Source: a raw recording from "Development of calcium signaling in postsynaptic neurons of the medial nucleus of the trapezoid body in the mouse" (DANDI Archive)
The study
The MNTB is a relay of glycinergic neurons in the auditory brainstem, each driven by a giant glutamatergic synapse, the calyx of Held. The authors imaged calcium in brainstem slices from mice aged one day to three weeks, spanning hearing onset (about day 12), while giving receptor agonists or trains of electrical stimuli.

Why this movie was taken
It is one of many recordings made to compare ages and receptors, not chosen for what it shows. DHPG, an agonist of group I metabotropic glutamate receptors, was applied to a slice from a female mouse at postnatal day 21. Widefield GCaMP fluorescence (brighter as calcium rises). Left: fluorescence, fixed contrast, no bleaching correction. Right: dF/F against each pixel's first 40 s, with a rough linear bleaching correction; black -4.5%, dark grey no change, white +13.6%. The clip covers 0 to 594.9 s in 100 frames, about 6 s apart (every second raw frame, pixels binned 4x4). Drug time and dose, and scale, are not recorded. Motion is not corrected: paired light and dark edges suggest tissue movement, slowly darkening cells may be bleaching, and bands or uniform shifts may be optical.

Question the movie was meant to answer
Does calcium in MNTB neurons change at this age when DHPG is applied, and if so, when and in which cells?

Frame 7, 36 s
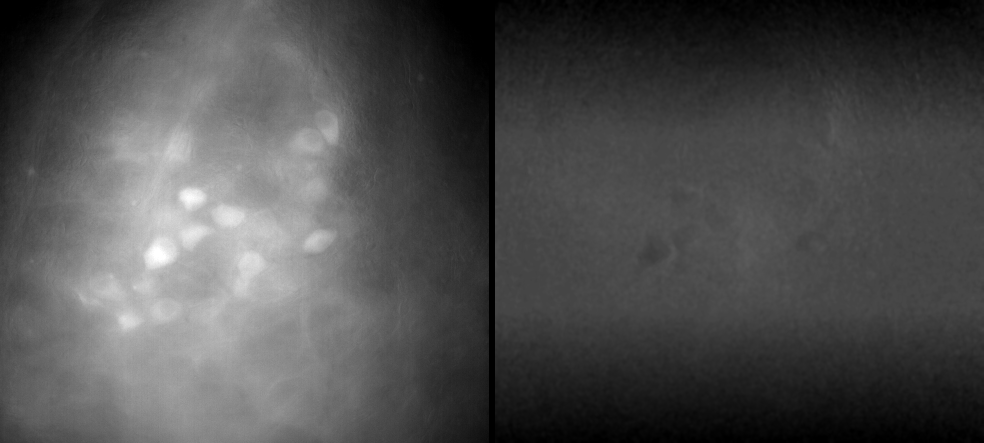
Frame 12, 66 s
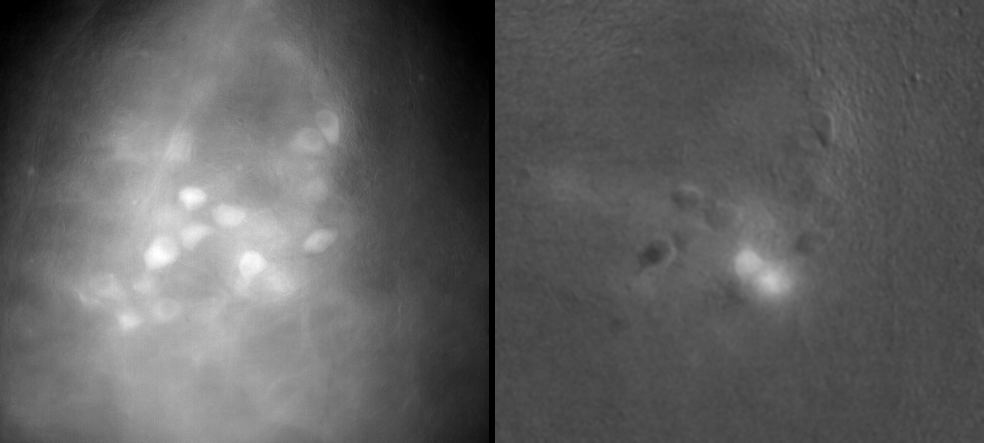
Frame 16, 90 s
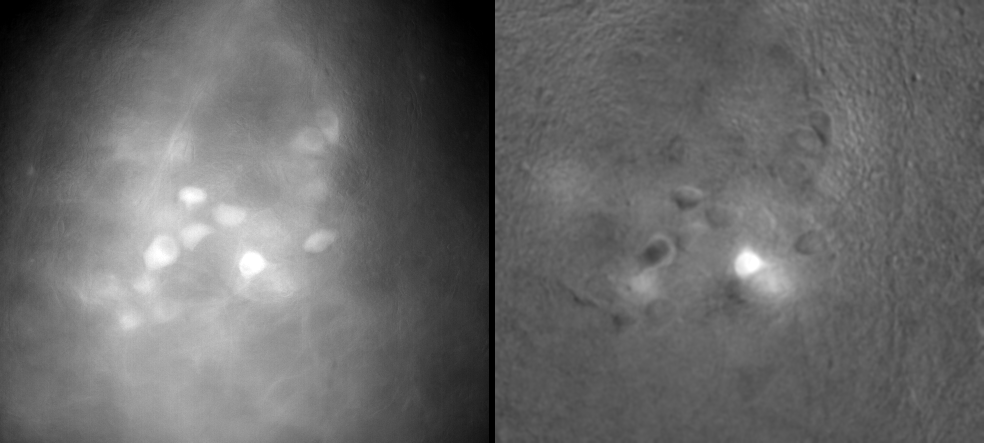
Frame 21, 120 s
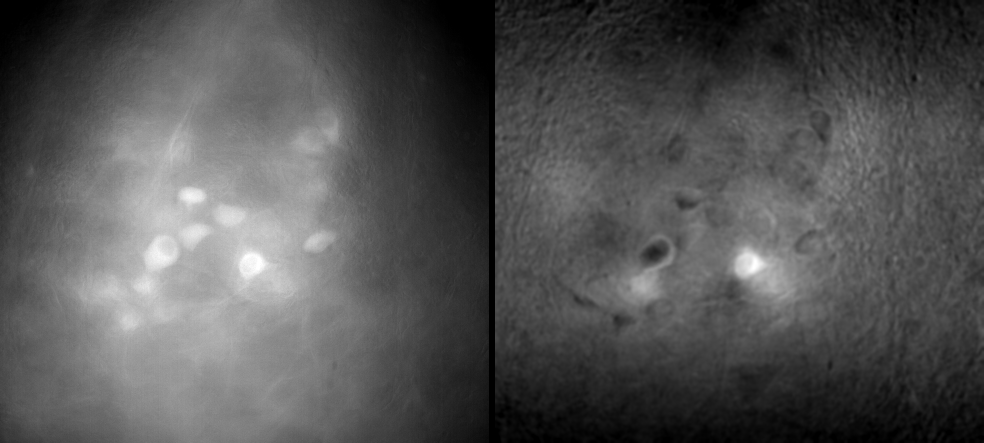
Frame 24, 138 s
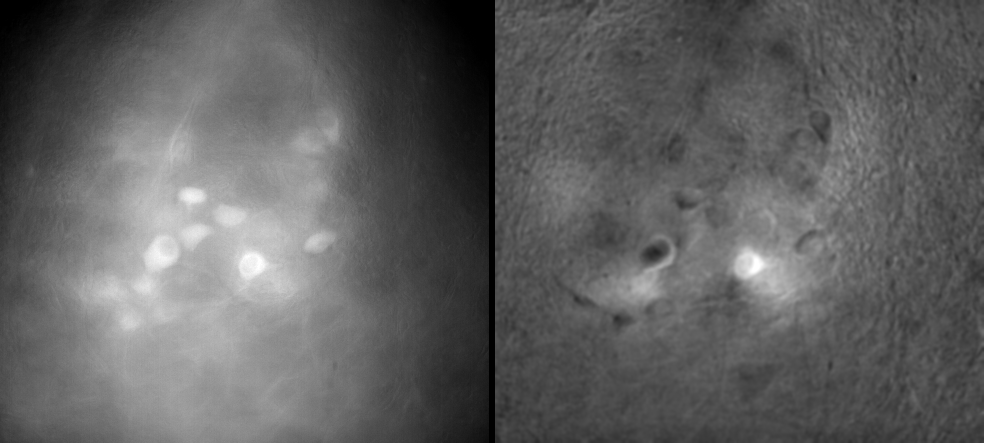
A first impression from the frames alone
Sustained calcium rises confined to one row of cells, recruited one after another but not as a simple wave. Seen: the pair brightens between 36 and 48 s, the third cell from about 72 s, the late responder from about 138 s, and the gap soma with its blurred neighbour from about 192 s. All lie along one side of the cluster; the sharp somata on the other side never brighten as a whole. The order jumps from the pair to the far end of the row and then back into the gap, so a single diffusing front or nearest-neighbour spread does not fit easily. Established: group I mGluRs can drive IP3-mediated store release and depolarisation. Inference: the row may differ in mGluR signalling, depth or drug access, or may be a spontaneously active subgroup. Drug time is unknown and the cells are few.

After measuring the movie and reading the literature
Six dim brainstem neurons brighten one by one
In one slice from a three-week-old mouse, six dim or blurred nerve cells along one edge of a cluster brightened at separate times over about three minutes while eight other measured cells did not, but when the drug arrived is not recorded, so whether it caused this cannot be told.

The link between these rises and DHPG cannot be tested in this file: no drug time is stored and no P21 vehicle movie exists among those offered. What follows is one slice.

The source paper finds that MNTB neurons have almost lost their group I mGluR calcium response by three weeks, with a mean of 1.7% at P21. Here 6 of 14 measured somata brighten. Two blind searches found only those six. They rise 2.3 to 7.6% in four frames; eight other somata reach at most 1.1% and 300 soma-free spots at most 1.9%. Onsets are about 42 s for the pair, 54 to 72 s for the third cell, 102 s for an overlooked transient in the late responder followed by a ramp from 132 s, then about 190 and 216 s. The rises are uniform across each soma with little movement at the time, unlike drifting edges. The last two are less secure: they begin near a tissue step, one comes into focus late, and its gain is partly its surround darkening.

The six lie along one side, but another cell in that row stays flat. Responders are also dimmer and mostly blurred, so position, depth and health are confounded. Bright, calcium-loaded neurons at a slice surface can be unresponsive (PMC11232372). Six cells neither show nor exclude a wave (p = 0.28).

In a P7 movie a field-wide rise runs from about 140 to 330 s, fitting the paper's 3-min application. On that schedule 4 of 7 onsets precede the drug. This is borrowed timing; the P13 slow rise begins at about 168 s. Against a spontaneous origin, four other movies show no comparable separate rises in their first 23 frames. Against a drug origin, 0 of 2 other P21 slices repeat the sequence. Minute-long spontaneous rises in individual neurons are known in striatal slices, though partly synchronous (PMC3893197).

I put spontaneous or stress-related rises, perhaps joined later by a drug effect, at about 50%, and an asynchronous DHPG response at about 30%. Sampling every 6 s limits onset precision but would not create these rises (inference). The passages of the paper I read do not describe them, and its figures were unavailable. The drug time of this recording, then P21 vehicle slices, would decide.

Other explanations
1. Asynchronous DHPG response of a subgroup (about 30%). For: mGluR1/5 in MNTB neurons, store release, DHPG-evoked spikes in 2 of 10 cells at 2 to 3 weeks; later onsets near the estimated drug time. Against: needs drug before 42 s to cover all cells; 0 of 2 other P21 DHPG slices repeat it.
2. Depth or drug access, as a reason for confinement. Responders' baseline contrast 195 to 433 against 564 to 1108 in seven measured non-responders, so brightness, depth, health and position are confounded. Does not by itself explain onsets up to about 3 min apart.
3. Bright cells are calcium-loaded, damaged and unresponsive, leaving the dimmer row free to respond. GCaMP-filled neurons crowd slice surfaces and do not join evoked activity (PMC11232372). Untested here; compatible with either timing.
4. Focus or movement: unlikely for the first four cells (under 2%; quadrants equal, movement 0.4 px or less). For the last two about 10%: uniform with 0.4 px or less of movement at their steepest, but see the step, sharpening and surround darkening.
5. Spreading wave: neither supported nor excluded.

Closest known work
Nearest: PMC13679670 (opened, passages): same dataset, population DHPG response declining by P21. Left as new: the single-cell timing and layout in one slice.
PMC3893197 (opened, passages): spontaneous slow calcium rises up to about 200 s in striatal slice neurons, mGluR5- and store-dependent, no agonist. Same: minute-long single-cell rises. Differs: striatum, with multicellular synchrony.
PMC11232372 (opened, passages): GCaMP-filled, injured surface neurons do not join evoked activity. Same: bright cells silent. Differs: neonatal neocortex; no staggered rises in passages read.
PMC12839610 (opened, passages): non-simultaneous responses of hippocampal neurons to bath stimuli, delays to 80 s. Same: staggered onsets. Differs: other region and agonists, GABA-dependent delay.
PMC10330867 and PMC7480245 (DHPG effects on transmission in MNTB, cited by the source): not in the open collection, not read.

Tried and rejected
- Edge motion for the first four rises: rejected.
- Saturation hiding rises in sharp cells: rejected with the right panel, unclipped there.
- Band flicker: handled by same-row references.
- Distance against onset: uninformative (p = 0.28).
- Drug arrival from this movie's own field or non-responders: no clear step.
- Pre-drug spontaneous rises in other movies, as support: searched, none comparable; this counts against spontaneous events being common.
- Steepest-rise estimate for P13 (frame 88): discarded; onset read from listed values.
- Left-panel intensities: gamma direction uncertain, used for timing and contrast only.
- Excerpting: every second raw frame, 4x4 binning and the dF/F correction could blur onsets by about 6 s and merge overlapping cells in widefield, and the linear bleaching correction could tilt slow ramps; they could not make separate abrupt somatic rises (inference; steps also seen in the uncorrected left panel).

